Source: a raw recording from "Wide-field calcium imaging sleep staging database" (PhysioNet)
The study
A collection of wide-field GCaMP recordings from 12 mice, taken at 16.81 Hz and scored by the authors in 10 s epochs as wake, NREM sleep, REM sleep or artefact. The GCaMP variant and mouse line are not given.

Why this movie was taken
It is one recording of many in the database, and this minute was picked to hold a change of scored state if there was one, not for what it shows. It is a live view of the whole dorsal cortex, front apparently up; single cells are not resolved. Grey level reports the processed calcium signal: mid-grey is baseline, white +1.6%, black -1.6%, with one contrast throughout; outside the brain is black. The whole-brain mean appears to have been removed, so shared slow waves are hidden and regions can look opposed. The authors scored 0 to 30 s as NREM and 30 to 60 s as REM. No stimulus is mentioned. The 504 frames span 0 to 60 s, each the mean of 2 (about 0.12 s per frame), enlarged 4-fold. Scale not recorded.

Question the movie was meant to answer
How is the relative calcium signal distributed over the cortex through this minute, and does its pattern or timing differ between the scored states, if at all?

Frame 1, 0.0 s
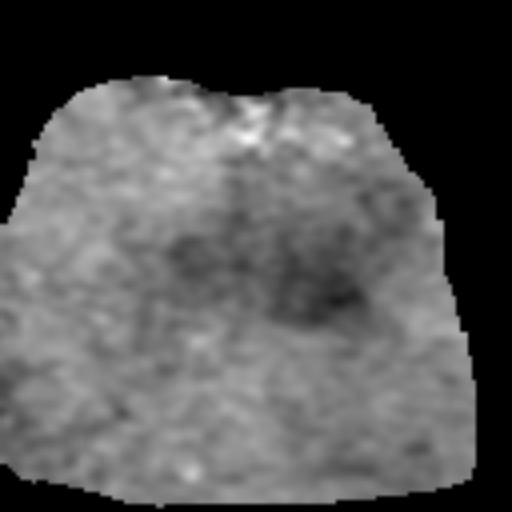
The dorsal cortex of a mouse is seen here as two hemispheres meeting at the midline, with frontal motor areas in front, somatosensory areas at the middle and sides, and retrosplenial and visual areas behind. GCaMP brightens when calcium enters active neurons, so each point pools spiking and synaptic activity from many cells and their processes. In NREM sleep, as known from other work, cortical and thalamic neurons alternate between depolarised firing and hyperpolarised silence, often as waves crossing the cortex. In REM, cholinergic drive rises and the large slow waves generally weaken. This minute spans a scored NREM-to-REM change, testing whether regional balance or timing shifts with it.

The cortex is now in scored NREM, and its activity is uneven. Medial central to parietal cortex is below the rest, most deeply in one hemisphere (the right, if viewed from above), with a smaller, weaker trough near the matching site opposite. That partial symmetry suggests callosally or thalamically coupled areas, probably the medial somatosensory-parietal territory, in a relatively quiet phase. Frontal cortex near the midline holds small high patches, though vessels or the brain edge could contribute. Most lateral and posterior cortex sits near baseline. Because the shared mean appears to have been removed, the trough means less active than the rest, not necessarily silent, and one frame cannot show whether it is a travelling wave.

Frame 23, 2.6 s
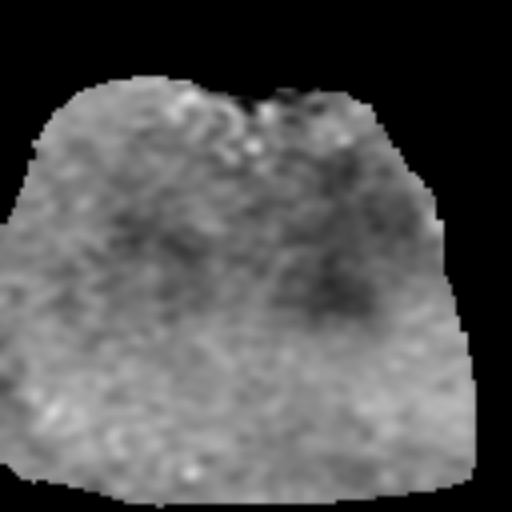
The quiet phase of medial somatosensory-parietal cortex waxes and wanes in place rather than sweeping across the cortex, which argues against a single travelling wave. The deepest trough, in the right hemisphere, holds its site through about 1.3 s, becomes shallow by 2.1 s, then deepens again by 2.6 s. This time it extends forward and sideways into probable motor and lateral somatosensory cortex, while the left hemisphere's weaker trough also reaches further laterally. Frontal cortex, relatively high at first on the left, has lost that advantage, and posterior cortex, probably visual and retrosplenial, now sits relatively higher.

Both hemispheres thus shift toward an anterior-low, posterior-high balance, probably through shared thalamic or callosal input to matching areas. Local NREM down states could contribute, but mean removal means posterior activation would also lower the front, and slow haemodynamic signal may remain. The frontal midline patches rearrange from moment to moment, so they are probably vessel or edge noise rather than steady local firing.

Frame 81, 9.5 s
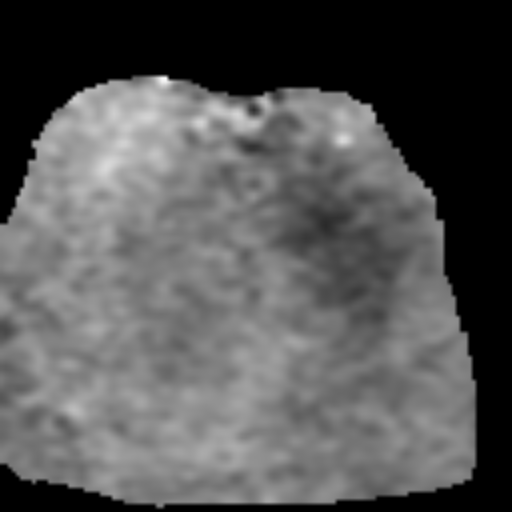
Both hemispheres' sensorimotor cortex settles into a shared relatively quiet phase, then largely leaves it together. The matching medial somatosensory-parietal troughs are already strong by 3.3 s, deepest on the right, and stay low until about 7.5 s, while posterior, probably visual and retrosplenial, cortex stays relatively high behind a fairly sharp border. That border suggests a division between cortical areas with different inputs, and the mirror symmetry again fits shared thalamic or callosal drive.

The quiet phase lasts about 5 s, far longer than a single NREM down state (usually a fraction of a second in other work), so its slow part is more likely a modulation of excitability, or residual haemodynamics. Its depth also swings from moment to moment, and it ends abruptly: between about 7.5 and 7.8 s the right core rises from -1.3 to -0.4%, the left reaches the mean, and posterior cortex falls. Both troughs then return only partly. Through 9.5 s the two sides keep rising and falling in step, the left nearly vanishing at some moments while the right stays low further forward, so the hemispheres remain coupled at different depths.

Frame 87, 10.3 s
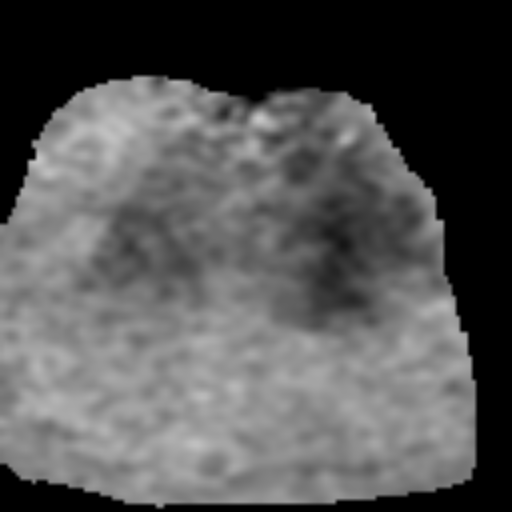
Sensorimotor cortex in both hemispheres passes through two rapid relative quiet phases in under a second, riding on the slower modulation. The paired troughs are marked at 9.7 s, fade by 9.9 s until the left almost vanishes, then return together at 10.0 to 10.1 s. By 10.3 s both have eased, the right remaining deeper as it does at every stage. The spacing, about 0.4 s, falls in the delta range typical of NREM, though two cycles cannot establish a rhythm. Slow vessel dilation cannot change this fast, but pulsation, breathing or noise shared across the recording could. Some reversals take a single 0.12 s step, shorter than the half-decay of even fast GCaMP6 in mice (about 0.14 s or more; PMC4177405). Coordinated cortical down states are therefore possible but not the only cause.

Posterior cortex swings the opposite way, as mean removal would produce from a change in either region. The troughs re-form at nearly the same sites, with the same posterior border, and the two sides change within the same frame, so no sweep is resolved.

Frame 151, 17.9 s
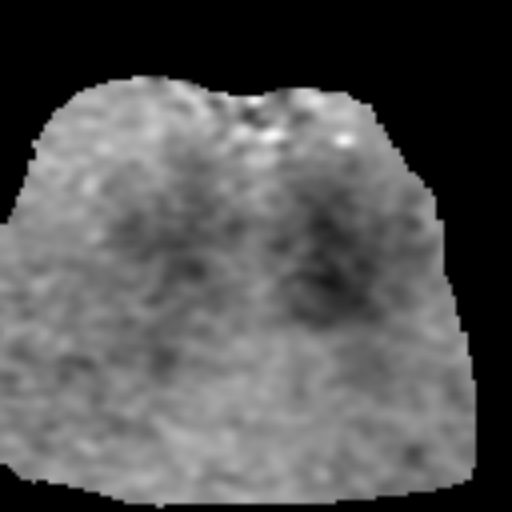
Sensorimotor cortex of both hemispheres stays relatively quiet throughout, so a slow component lasting several seconds underlies the fast fluctuations seen around 10 s. The fast paired swings continue on top of it, irregularly rather than as a clear delta rhythm. Around 15 to 16 s the quiet zone is broadest, reaching forward into probable medial motor cortex on both sides, then eases by 17.9 s, with the right still deeper. Such paired spread fits a shared thalamic or neuromodulatory influence, though residual haemodynamics could produce it too.

Right posterolateral cortex, probably visual, becomes much more active than its surroundings from about 12.8 s, peaks near 13.7 s at about +0.8% and fades by about 14.5 s, with little rise at the matching left site. It starts within about 0.25 s, which favours firing, and the sensorimotor troughs deepen while it lasts. At 1.5 s or so, it is more plausibly a spell of local activation or several NREM up states than one, and it shows that activity need not be bilateral. By 17.9 s the left posterior cortex has become patchily lower and the sensorimotor-posterior contrast has softened, while the scored state remains NREM.

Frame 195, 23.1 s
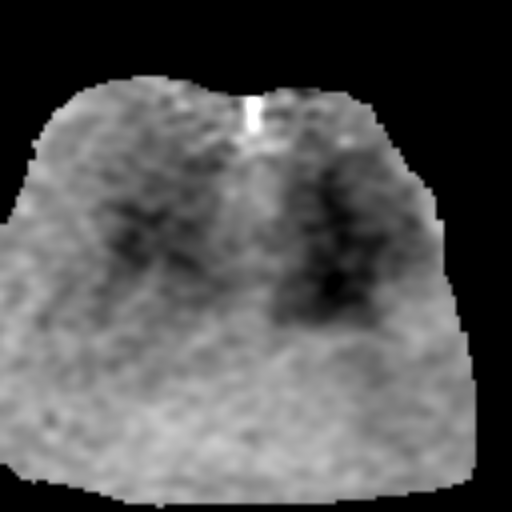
Sensorimotor cortex drops into a deep, bilateral relative quiet phase by 23.1 s, after several seconds of weaker, flickering suppression. From 18.7 to 20.5 s the right trough shrinks toward its parietal core; around 22 s it deepens for a few frames, mainly on the right, and is shallow again by 22.4 s. Over the next 0.7 s both troughs deepen and reach forward into probable motor cortex, and this time the change persists to 23.1 s. That speed is too fast for vessel dilation, so a coordinated NREM down state is plausible, though relative activation elsewhere could contribute.

Posterior cortex meanwhile loses its advantage. Right visual cortex falls below the mean, to about -0.3% near 20 to 21 s, and reduced activity also reaches back into left parietal, possibly anterior visual, cortex, leaving a high strip along the posterior midline. As the sensorimotor troughs deepen near 23 s, the posterior side returns above the mean and the more forward border re-forms. The border I described as recurring is therefore not fixed. The right core is low throughout, so a persistent local difference, perhaps vascular in part, probably underlies the fluctuations. All this remains within scored NREM.

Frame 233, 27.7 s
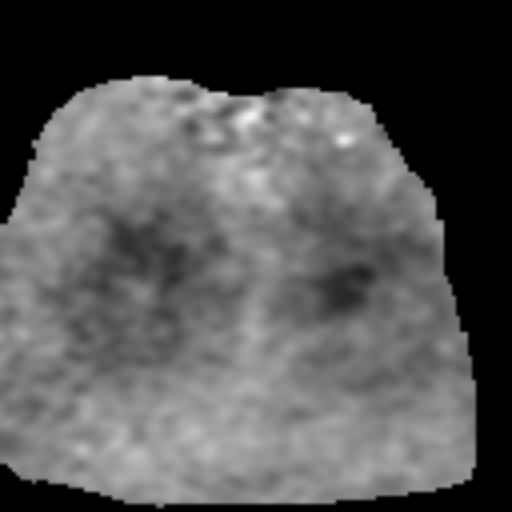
Sensorimotor cortex of both hemispheres deepens further over about 2 s, then partly recovers, and the imbalance between the sides shrinks. Fast swings ride on this ramp: the paired troughs look shallower at 23.9 s and deeper at 24.7 s, but underneath the left falls steadily from about -0.8 to -1.2% by 25 s, while the right parietal core reaches the display floor. A change this gradual fits slow modulation of excitability, or residual haemodynamics, more than one down state. From 25.4 to 27.0 s motor cortex recovers, but the right parietal core stays deep, which supports a persistent local component.

Medial frontal cortex rises over the same seconds, from near the mean at 23 s to about +0.5% along the midline, and spreads modestly to both sides. Probable medial motor or cingulate firing could explain it, though the sinus lies there too.

By 27.7 s the right core has shrunk and become shallow, while the left quiet zone extends back through parietal, possibly anterior visual, cortex and is now the broader of the two. Although the scored REM boundary is near, similar shallow phases occurred earlier in NREM, so this is not evidence of a transition.

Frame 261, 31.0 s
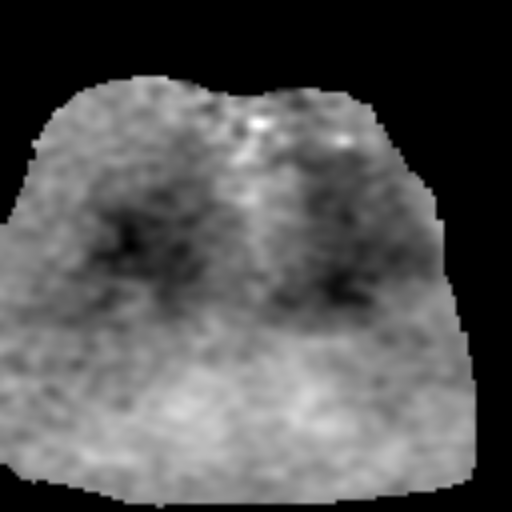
Sensorimotor cortex keeps fluctuating in the same paired territories as the score passes from NREM to REM at 30 s, with no abrupt switch in pattern. The left quiet zone withdraws from parietal cortex by 28.7 to 29.3 s, restoring the more forward posterior border. The right parietal core deepens to the display floor by 29.9 s. Both troughs then weaken briefly, the right much more, and return within about 0.2 s; by 31.0 s the quiet zone reaches into probable motor cortex, especially on the right, and the sides are more nearly matched.

Medial frontal cortex is clearly active through the last 2 s of scored NREM, at about +0.55% and extending to both sides of the midline, and declines after 30 s as motor cortex becomes quieter. Posterior cortex meanwhile rises from about 30.4 s, forming paired high patches beside the midline at 31.0 s, probably retrosplenial or medial visual. In other mice, occipital and retrosplenial activation dominates REM, but the same pattern also appears in NREM and becomes more frequent in the 20 s before REM (PMC9653484). Early REM drive is thus possible, but mean removal couples front and back. With 10 s scoring, the transition may also be gradual or offset from 30 s.

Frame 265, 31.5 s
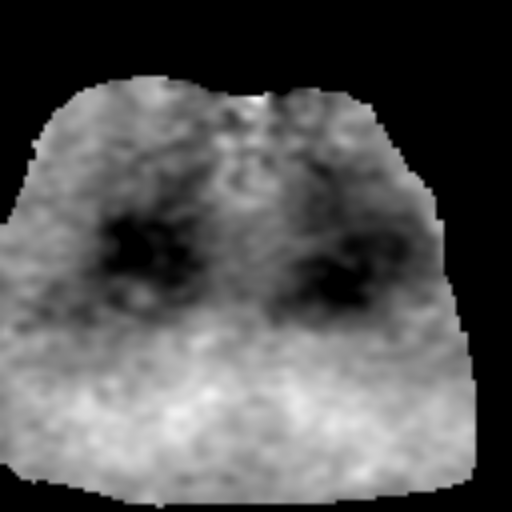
Posterior cortex becomes relatively more active over about half a second while the sensorimotor cortex of both hemispheres falls further below the mean, so the front-back contrast sharpens rather than changing its layout. The high zone begins as paired patches beside the midline, probably retrosplenial or medial visual, and by 31.4 s extends laterally into probable visual cortex on both sides. Both sensorimotor troughs deepen in place, fastest between 31.3 and 31.4 s, and their cores reach the display floor. The left has deepened far beyond its usual NREM level, but with the cores at the floor their true depths cannot be compared.

This fits early REM: in other mice the retrosplenial and visual cortex are most active then and the motor cortex is suppressed (PMC9653484), and thalamic input layers of primary sensory cortex can still show slow waves (PMC6560081). A late NREM fluctuation remains possible. Mean removal could also make strong posterior activation alone appear as sensorimotor suppression. The contrast persists at 31.5 s, but one such episode cannot separate the states.

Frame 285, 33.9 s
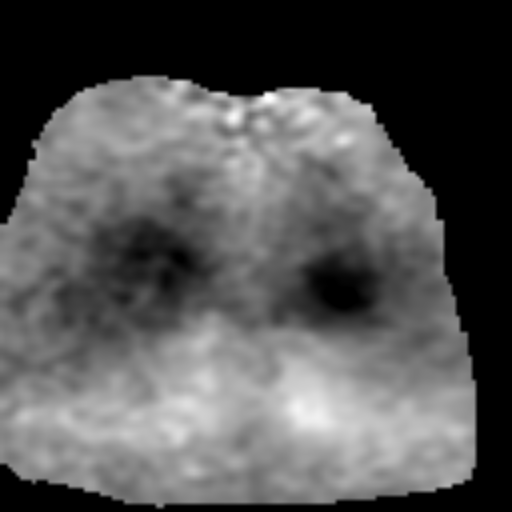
Posterior cortex holds its relative activation throughout, peaking around 32 to 33 s at about +1.0% on both sides before beginning to ease, while the sensorimotor quiet phase peaks and then contracts. Both troughs are broadest around 31.8 s, reaching into probable motor cortex. Motor cortex then returns toward the mean, with its clearest step between 32.7 and 33.0 s. The left sensorimotor trough eases from about -1.5 to -1.2% and spreads back toward lateral parietal cortex, but is still deeper than through most of NREM. The right parietal core stays at or close to the display floor, so it is compact and persistent, but its true depth relative to the left cannot be judged.

The posterior high zone also narrows to paired patches beside the midline, the right with the brightest focus, probably medial visual or lateral retrosplenial cortex, while left lateral visual cortex falls to the mean. An activation lasting several seconds fits REM's cholinergic drive, with motor areas leaving their quiet phase separately. However, contrasts of similar duration, though weaker, occurred in NREM, and mean removal ties the regions together.

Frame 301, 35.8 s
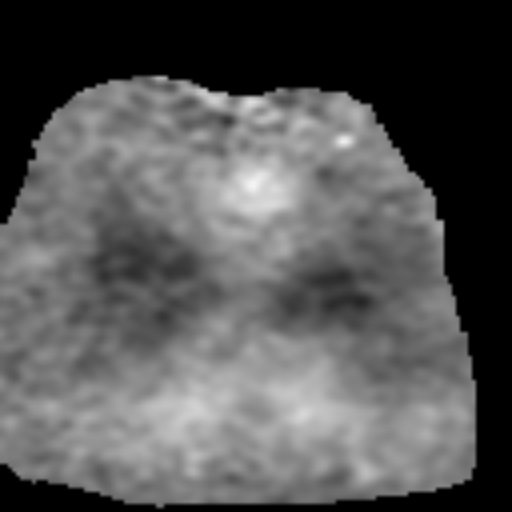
Medial frontal cortex becomes gradually more active around the midline, from about +0.3% at 33.9 s to +0.55% by 35.6 s, while the long sensorimotor quiet phase begins to ease. The narrow midline strip widens slowly, probably reflecting medial secondary motor cortex, perhaps with anterior cingulate input, though sinus signal remains possible. At 35.8 s it gives way to a broad, rounded high zone of about +0.9%, but this jump occupies one frame and does not by itself show a burst of firing: in that same frame both sensorimotor troughs become shallower and posterior cortex falls, the fast opposed swing seen repeatedly in this minute.

The sensorimotor troughs otherwise lose only a little depth, and the right parietal core stays near the display floor to 35.4 s. Posterior cortex keeps its paired medial patches at about +0.75%, slowly declining. Medial motor activity thus rises on a time scale of seconds while posterior activation persists, so the two are not simply exchanging. Medial frontal cortex was about as high at the end of scored NREM, so this rise does not mark REM.

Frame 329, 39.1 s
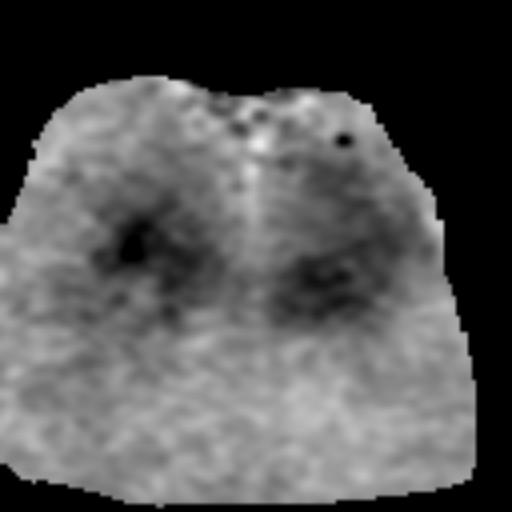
Medial frontal cortex stays active and motor cortex joins it, before motor cortex falls back into the sensorimotor quiet phase. The frontal high zone spreads forward and to both sides by 36.4 s, and motor cortex on both sides sits slightly above the mean until about 37.8 s, so several areas in front of the troughs are probably active together. The high zone weakens gradually, leaving a narrow midline strip, possibly medial cortex or sinus, by 39.1 s. Right motor cortex falls to about -0.6%, mostly after 38.5 s. A small fixed spot at the right frontal pole also turns from bright to dark between about 37.6 and 39.2 s, which looks optical rather than neural.

The sensorimotor troughs swing from frame to frame but ease overall by 37 s, the right more than the left. Both then deepen again by 39.1 s, and the left core is now compact and deeper than the right: local sensorimotor circuits, perhaps limb areas, are not locked to right-sided dominance.

Posterior cortex declines over the same seconds, from about +0.65 to +0.3% before a small recovery, and its medial patches blend into a weaker, more even zone. The front-back contrast thus weakens markedly within scored REM, though mean removal links the regions.

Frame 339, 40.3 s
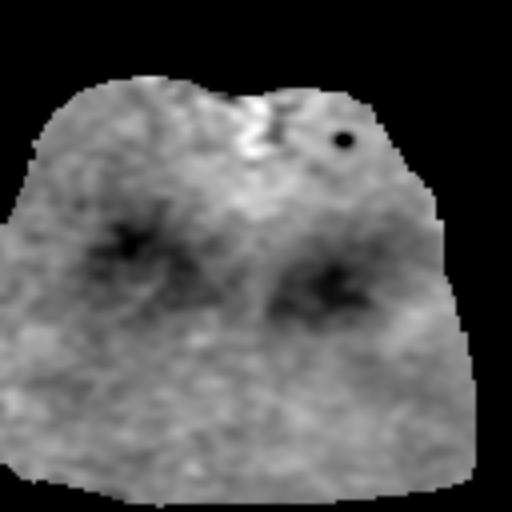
Medial frontal cortex becomes more active again, and motor cortex on both sides leaves the quiet phase. The narrow midline strip widens by about 39.5 s into a broad zone on both sides, probably secondary motor cortex with possible cingulate input, and reaches about +0.8%. Its strength fluctuates from frame to frame, but the rise is sustained. Right motor cortex climbs from about -0.5% to +0.25%, mostly between 39.9 and 40.2 s, and left motor cortex rises with it, so a common drive is likely. Because medial frontal cortex had stayed somewhat high since the previous rise, this is a renewed surge rather than a separate burst, and midline sinus signal may contribute.

The sensorimotor troughs stay deep throughout, so motor and somatosensory-parietal circuits separate again. The right core regains its depth and the sides are nearly matched, so the left's lead was brief. Posterior cortex, about +0.4% until 39.7 s, settles closer to the mean by 40.3 s, except for a small high patch at the right lateral margin, possibly auditory or lateral visual cortex. Activity has thus shifted forward, although mean removal could create part of that opposition.

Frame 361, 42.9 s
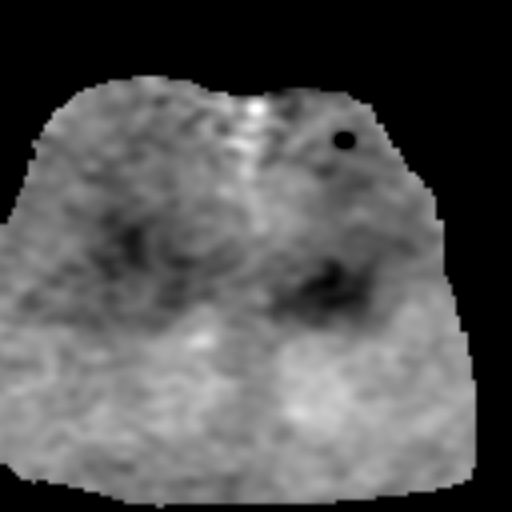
Cortical activity moves from front to back in one gradual exchange. Medial frontal and motor cortex, probably including secondary motor, are highest on both sides near 41 s, with motor cortex about +0.4%. Motor cortex then falls steadily from 41.4 s to about -0.35% by 42.9 s, a decline about as slow as its rise. The medial frontal zone holds until about 42.2 s and then shrinks to a narrow midline strip.

Posterior cortex rises as motor cortex falls, from the mean at 41.3 s to about +0.75% on the right and +0.5% on the left: paired patches beside the midline, probably medial visual or lateral retrosplenial cortex, emerge at 41.6 s, are clear by 42.5 s and broaden by 42.9 s. Motor and posterior cortex mirror each other almost exactly, which mean removal could produce from one changing region. Front and back are both above the mean only while these opposite trends cross, apart from the medial frontal strip, which lags the motor decline. Separate drives, perhaps partly cholinergic in REM, are therefore possible but not required.

The sensorimotor troughs ease around 41.2 s and deepen by 42.1 s. The right parietal core becomes compact and deep again, so the near match at 40.3 s was temporary.

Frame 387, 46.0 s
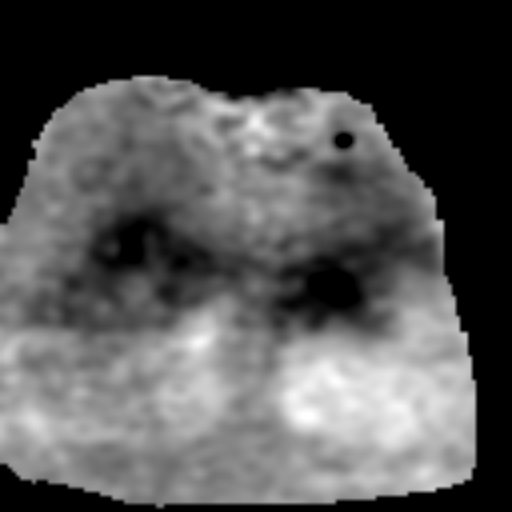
Right posterior cortex becomes steadily more active over about 3 s, while the sensorimotor quiet phase fluctuates and finally deepens on both sides. The right high zone begins as a patch beside the midline, probably medial visual or lateral retrosplenial cortex, and by 45.6 to 46.0 s spreads laterally through probable visual cortex, reaching about +1.2%. The left medial patch holds near +0.65% from 43.4 s, so the later drive is lateralised. REM-related visual activation, known from other work (PMC9653484), is plausible, but slow haemodynamics could contribute to so gradual a rise.

Both troughs are deeper near 43.4 and 44.4 s and from 45.4 s, and shallower between, most clearly on the right, a spacing of about 1 s. Right posterior cortex swings the opposite way on top of its slow rise, dropping each time the troughs ease, for example from about +1.0 to +0.7% near 43.6 s. The fast changes are therefore shared between the regions, or made to look shared by mean removal, and cannot be assigned to local sensorimotor slow waves alone. By 46.0 s both cores reach the display floor, and the right trough extends into probable lateral somatosensory cortex, while medial motor cortex is spared.

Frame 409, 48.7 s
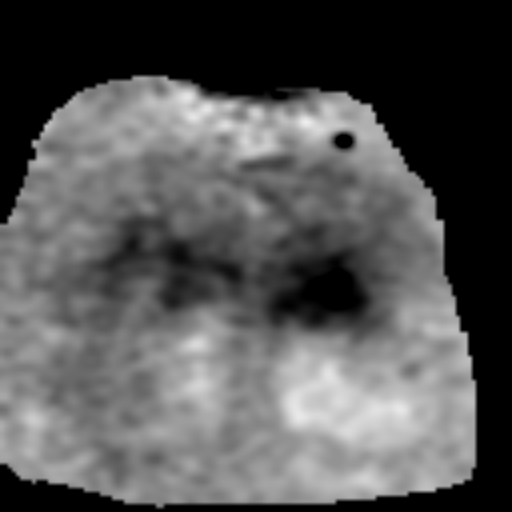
The sensorimotor cortex of the two hemispheres separates again: the left quiet phase wanes over about 2.7 s, while the right parietal core stays near the display floor. The left lateral trough eases gradually, from about -1.5 to -1.0%, leaving foci nearer the midline, so lateral sensorimotor circuits probably recover first. The right core lifts clearly only around 47.1 to 47.3 s, then returns to the floor, where its true depth cannot be followed. The right's lateral somatosensory extension also recedes.

Right posterior cortex, probably visual, is most active around 46 to 47 s and then gradually declines. It hardly changes when the right core lifts at 47.1 s, which supports a partly separate, slower drive or residual haemodynamics, although its smaller fast swings usually oppose those of the troughs. Left lateral visual-parietal cortex rises briefly above the mean near 47 s, then falls below it by 48.7 s while the left medial patch persists.

Medial frontal cortex, near or above the mean since late NREM, falls to about -0.4% by 48.7 s. The earlier frontal advantage is therefore lost while scored REM continues. The high frontal margin at 48.7 s comes with altered edge texture, so motion or vessels could explain it as well as firing.

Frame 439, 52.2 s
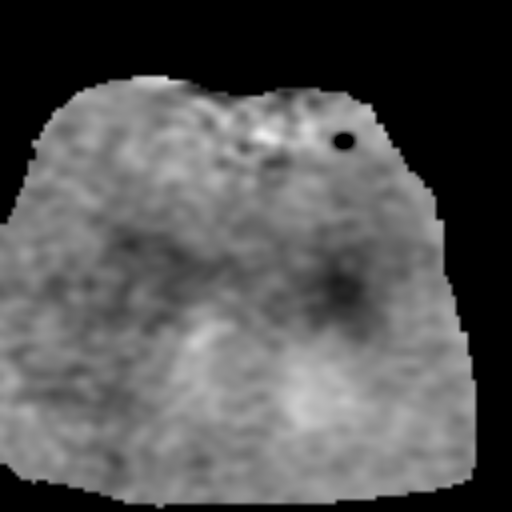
The sensorimotor and posterior cortex lose much of their opposition over about 3 s, returning to about the evenness seen around 38 and 41 s in scored REM. The left trough eases gradually from about -1.0 to -0.7%, with frame-to-frame swings that make it look briefly deeper at 49.3 s and shallower just after. The right parietal core stays at the display floor until about 51 s and is clearly off it by 52.2 s, when right motor cortex has also returned close to the mean. Medial frontal cortex partly recovers from its low level.

Right posterior cortex, probably visual and retrosplenial, declines over the same seconds, from about +0.9 to +0.6%, though its medial patches persist on both sides. A weakening shared thalamic or neuromodulatory drive could explain this; mean removal links the opposing signals, and so slow a change may include haemodynamics. Left lateral visual-parietal cortex stays patchily low, so the fading is not uniform. A similar shallow phase occurred in NREM at 27.7 s, so the softening does not separate the states.

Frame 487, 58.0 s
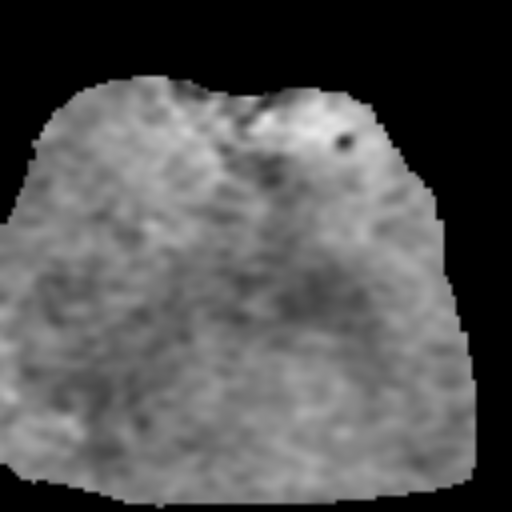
Sensorimotor and posterior cortex briefly strengthen their opposition, then lose most of it. Around 52.7 to 53.1 s right visual cortex returns to about +0.8% as both troughs deepen slightly. The left trough then fades through about 57 s, while the right parietal core stays deep until about 55.7 s. At 56.1 s a weak quiet zone reaches forward through right medial motor cortex, and around 57.0 s both troughs almost vanish for a moment. They return partly, but the right averages only about -0.9% and the left -0.3%. The slow fading suggests a waning drive, while the briefest swings may be recording noise as much as neural recovery.

Posterior medial patches, probably retrosplenial and visual, soften earlier, mostly between 53 and 54.5 s, so posterior drive probably wanes before the right core recovers and the two are only loosely coupled. Medial frontal cortex, high earlier in REM, remains low, as does left lateral visual-parietal cortex. The right frontal pole becomes high from about 54.5 s, but a nearby fixed optical spot also changes at 52 to 55 s, so edge or optical signal may contribute. REM thus contains both strong and weak opposition, as NREM did, so the pattern alone does not separate the states in this minute.

